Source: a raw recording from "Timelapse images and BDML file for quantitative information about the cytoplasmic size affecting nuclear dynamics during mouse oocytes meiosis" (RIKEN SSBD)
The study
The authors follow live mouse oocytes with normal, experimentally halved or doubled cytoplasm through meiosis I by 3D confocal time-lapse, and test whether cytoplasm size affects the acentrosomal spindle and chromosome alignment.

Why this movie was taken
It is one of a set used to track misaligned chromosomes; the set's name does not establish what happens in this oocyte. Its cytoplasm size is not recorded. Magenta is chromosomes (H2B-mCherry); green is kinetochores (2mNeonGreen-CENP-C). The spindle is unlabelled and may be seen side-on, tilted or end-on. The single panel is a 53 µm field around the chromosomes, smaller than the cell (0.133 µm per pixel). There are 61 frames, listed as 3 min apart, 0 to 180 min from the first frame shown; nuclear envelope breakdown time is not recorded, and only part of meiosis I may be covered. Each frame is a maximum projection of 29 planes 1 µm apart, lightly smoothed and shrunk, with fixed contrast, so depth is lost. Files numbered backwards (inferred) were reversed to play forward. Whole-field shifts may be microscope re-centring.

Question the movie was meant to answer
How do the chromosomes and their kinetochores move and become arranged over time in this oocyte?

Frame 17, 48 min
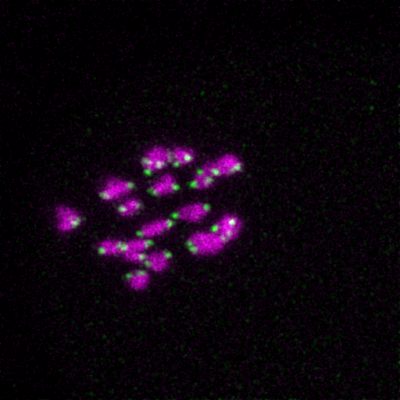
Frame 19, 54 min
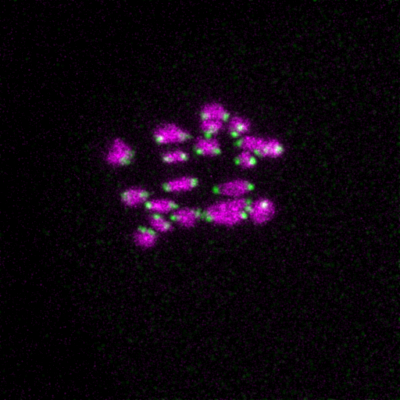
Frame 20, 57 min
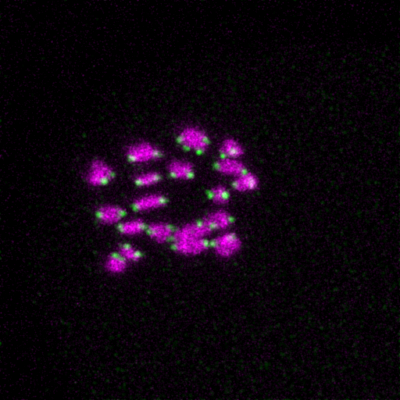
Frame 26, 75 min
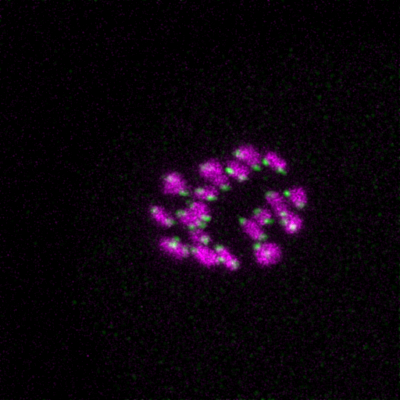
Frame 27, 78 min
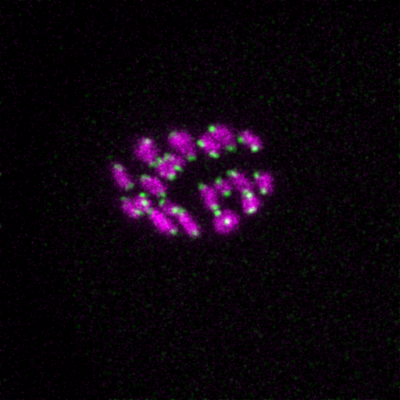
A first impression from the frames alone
The shared kinetochore axis turns through the bivalent group, so the equator may come to the laggard rather than the laggard to the equator. Seen: at 57 min most kinetochore pairs lie near horizontal, along the group's longer dimension. By 90 min they lie near vertical, across it, while the outer landmarks turn much less. The outermost left bivalent, displaced along the old axis (a presumed pole position), ends up along the side of the new arrangement after drawing in only about 1–2 µm. Many pairs stay clearly elongated in the image at 60, 66, 72, 78 and 87 min, so the axis probably did not swing through the line of sight. Established: acentrosomal spindles define their poles gradually. Inference: part of the narrowing credited to congression may be the pole axis being chosen again inside a nearly stationary chromosome shell. Such a change could rescue a polar bivalent with little transport.

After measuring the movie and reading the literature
Chromosome axes turn more than the chromosome group
In one mouse egg cell, all eight chromosome pairs that could be measured from start to finish swung their long axes the same way while the group's layout in the flat image turned less, but a tilted 3D rotation of the whole group could produce much of this, so it does not show that the spindle poles were chosen again.

The deciding test could not be run. Telling a turning pole axis from a turning chromosome group needs z-stacks and labelled poles; only flat projections exist here, and projection alone could produce much of the effect.

What is seen, in one oocyte: the pair direction changes from near horizontal at 57 min to near vertical at 90 min, while the outline's long axis stays within about 20° of horizontal. By hand tracking over 57–78 min, 8 of 8 pairs measurable at both ends rotated the same way, median 59° (48–77), while 12 bivalent centres rotated 23° (16–32) in the image. Automatic measures agree on direction but show almost no gap by 78 min (41° and 36° from frame 19) before it widens, when identities are no longer certain.

Two supporting claims do not hold. The landmarks are not nearly still: they turn, and foreshorten to 0.62 in one direction. The outer-left bivalent draws in by about 4.5 µm along the old axis, not 1–2 µm. Its own movement could explain its approach, although the axis turn would reduce its axial distance by a similar amount.

The main rival is ordinary: a group turning about a tilted axis makes pairs and centres appear to rotate by different amounts, without any pair passing through the line of sight. Centres alone predict 44° of the 59° (bootstrap 12–53), and one shared motion predicts 53°. Against it, the observed turn lies above that bootstrap range; pairs fit better with their own rotation (0.31 against about 0.45–0.49 µm); pairs turn 25° in the first 3 min while centres turn 3°; and the centres-only pair error (0.53 µm) exceeds that of simulated rigid groups (0.22–0.29). But the real group deforms more than either simulation, and simulated independent turning passes the shared fit. Neither model is excluded.

The excess of pairs over centres was not established in any of three other movies. 20160530_L3 has a similar swing (about 76°), but its centres turn 56°; 20160225_L2 is inconclusive; 20160527_L9 is mostly end-on.

The nearest paper I opened, PMC7253481, reports repeated reorganisation before stable bipolarity. PMC6063951 reports turns of single bivalents, and PMC11423871 whole-spindle rotation in MII. Left as new is only the comparison of pair axes with centres; the source paper could not be read.

I give about 0.5 to oblique whole-group rotation with deformation, 0.35 to a pole-axis turn or a mixture dominated by one, and 0.27 to the full novel reading, including its effect on the laggard.

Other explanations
1. Pole axis (microtubule direction) turning or being chosen again inside a slower chromosome shell. For: pairs turn more than centres in projection, lead at frames 20–21, and turn together (order 0.93–0.99); the centres-only pair error falls in the independent-turn simulations' range. Repeated reorganisation before stable bipolarity is published (PMC7253481). Against: no spindle or MTOC label; a shared rotation gives 53° of 59°; automatic measures show almost no gap by frame 27. About 0.35, including mixtures in which it is the larger part.

2. Independent re-biorientation of each bivalent. Against: 8 of 8 measured pairs turn the same way. For one bivalent only: the outer-left one's axis turned the opposite way. About 0.05 as the main cause.

3. Image or tracking artefact. Stage shifts cannot turn pairs and there are no duplicates; hand, automatic and texture measures agree on direction but not on the size of the mismatch. Hand centres were read once. Late step, frames 28–31, has uncertain identities. About 0.1 that this makes most of the mismatch.

4. Laggard rescued without transport. Not supported as stated: it moves about 4.5 µm along the old axis in projection, enough to account for its lost axial distance alone. The axis turn would give about the same (from about 14 to 9.4 µm had it not moved; my arithmetic). The two cannot be separated, and foreshortening by tilt may contribute.

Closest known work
Nearest opened: PMC7253481 (passages opened). Mouse oocyte MI spindles make multiple attempts to reorganise an apolar or multipolar mass into a bipolar spindle. Same: unstable poles in prometaphase I. Differs: the passages read report spindle shape, not pair axes against chromosome positions. Left as new: only that comparison, in projection, in one oocyte.

PMC12457643 (passages opened): prometaphase belt (citing Kitajima 2011, not available); MTOCs mapped along an axis taken from chromosome positions. Differs: that axis comes from the plate, so a turn of one against the other was not tested in the passages read.

PMC6063951 (passages opened): single driving bivalents rotate relative to the spindle axis in MI. Differs: individual flips, not a coherent turn.

PMC12214816 (passages opened): delayed bipolarization and misalignment after MPS1 inhibition. Differs: no axis turn in the passages read.

PMC11423871 (passages opened): live oocyte spindles (MII) often translate or rotate, some out of the image plane. Same as the favoured ordinary explanation. Differs: MII, a registration step only.

PMC9101661 and PMC5372006 (abstracts only): congression of polar chromosomes in mitosis.

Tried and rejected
Long-span registration of centre patterns (frame 20 to 31 directly): several near-equal optima, not used.
Identity tracking beyond frame 27: ambiguous after the abrupt flattening at frame 28.
Rigid 3D fit as a decisive test: rejected, because simulated independent turning passes it too.
First bootstrap crashed and was rerun.
Outline axis as a stand-in for rotation of the centres: rejected, because it stays near-horizontal while tracked centres turn 23°.
Not possible here: z-stack fits, pole or microtubule positions, oocyte-level statistics.

